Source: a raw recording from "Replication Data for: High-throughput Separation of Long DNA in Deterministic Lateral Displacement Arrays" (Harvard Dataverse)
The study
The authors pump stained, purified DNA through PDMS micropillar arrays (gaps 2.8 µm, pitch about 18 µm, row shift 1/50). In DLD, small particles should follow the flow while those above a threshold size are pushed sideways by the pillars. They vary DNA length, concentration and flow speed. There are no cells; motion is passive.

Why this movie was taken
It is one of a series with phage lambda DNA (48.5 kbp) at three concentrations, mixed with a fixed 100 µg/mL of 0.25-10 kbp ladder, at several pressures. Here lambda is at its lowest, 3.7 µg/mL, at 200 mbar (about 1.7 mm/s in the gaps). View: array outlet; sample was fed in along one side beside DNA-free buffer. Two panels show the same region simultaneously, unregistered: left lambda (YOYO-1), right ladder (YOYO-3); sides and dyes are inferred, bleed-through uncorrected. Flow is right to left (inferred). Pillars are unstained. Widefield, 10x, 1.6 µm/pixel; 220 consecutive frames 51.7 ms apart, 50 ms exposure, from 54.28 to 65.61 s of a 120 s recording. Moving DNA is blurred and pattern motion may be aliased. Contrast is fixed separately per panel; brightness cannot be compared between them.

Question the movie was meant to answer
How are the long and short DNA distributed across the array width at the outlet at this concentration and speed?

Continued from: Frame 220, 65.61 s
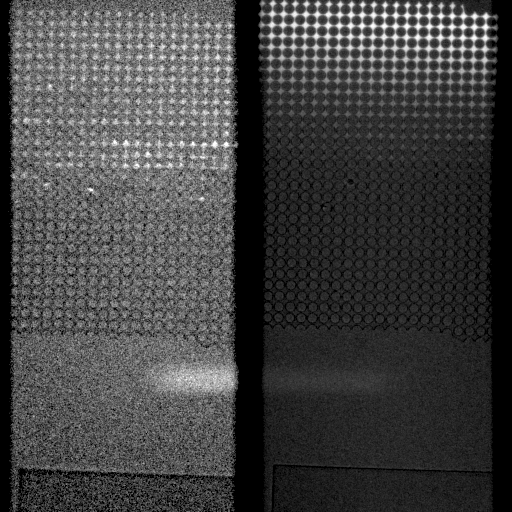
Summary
Flow carries lambda DNA and shorter ladder fragments through rows of pillars. Small coils should follow streamlines, while coils above the threshold size are bumped toward the buffer. Throughout 54.28–65.61 s, ladder DNA stays on the sample side and tapers steadily. Lambda-channel signal spreads more evenly from the sample side to the ladder's fading edge, and bursts ride on it mostly at that edge. A dense burst fills one lane at 56.35 s and spreads along it by 56.56 s. Later bursts are wider or split between lanes (60.28–62.61 s), and the broadest spans five clear rows at 63.02 s. The lambda peak wanders over about five rows. Farther into the buffer, sparse objects, probably clumps or long coils, repeatedly use one outer lane. They creep, pause, hop or run at up to about 1 mm/s, and most speed up as they cross the view. One streak comes apart (56.92 s). Several paused objects drift sampleward, some apparently into the next lane (57.59–57.85, 65.45–65.61 s). Burst fronts mostly average 0.6–1 mm/s, if not aliased.

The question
At this concentration and speed, ladder and lambda are partly separated. Allowing for lambda light in the ladder channel, the ladder falls to half its peak about eight rows from the sample-side edge. The lambda-channel signal holds nearly level and halves about six rows (100 µm) farther toward the buffer, with rare objects beyond. Size therefore still biases where DNA leaves, but the distributions overlap broadly. Much of the lambda-channel signal is steady: over half the mean persists in the dimmest frames even at the fading edge, where ladder bleed-through is too small to explain it. It is probably a continuous stream of unresolved lambda, though stuck DNA could add. The exact overlap stays uncertain, because ladder bleed-through is not calibrated. Without the inlet profile, displacement cannot be measured. Eleven seconds with few bursts is also a small sample, and one condition cannot show the effects of concentration or pressure.

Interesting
1. Lambda comes in bursts while the sample-side ladder stays steady to about 1% (56.19–56.76, 63.02 s). Ladder-channel signal rises with each burst two to four times more, relative to lambda, than in most isolated objects. Bleed-through alone is therefore unlikely; ladder may travel with lambda, or dye may have moved between them. Upstream trapping and release, or weak entanglement helped by the ladder, could cause the bursts. The bursts are clear; the cause is not. Compare inlet with outlet recordings, lambda with and without ladder, and single-dye controls, against the fluctuations expected from random arrival.

2. Outlying objects reuse one lane (58.47, 62.61, 64.42 s). They may be multimers: lambda has 12-base cohesive ends that can join molecules. Recurrence is fairly certain, identity speculative. Calibrate brightness against single lambda, then heat and quickly chill the sample or block the ends with oligonucleotides; multimers should become rarer.

3. Paused objects repeatedly drift sampleward, by a third of a row to a full row (54.28–54.49, 54.85–55.11, 57.02–57.28, 60.80–60.95, 61.01–61.11, 65.45–65.61 s). This is the direction undeflected DNA steps, so some displaced lambda probably follows the flow part of the time, squeezing slowly between pillars. The drift is well supported; lost displacement is probable. Two shifts follow the same path beside a dark particle in the array, so local blockage may contribute. Use short exposures at higher magnification, follow objects over 50 pillars, compare clean regions, and run rigid beads of similar size as controls.

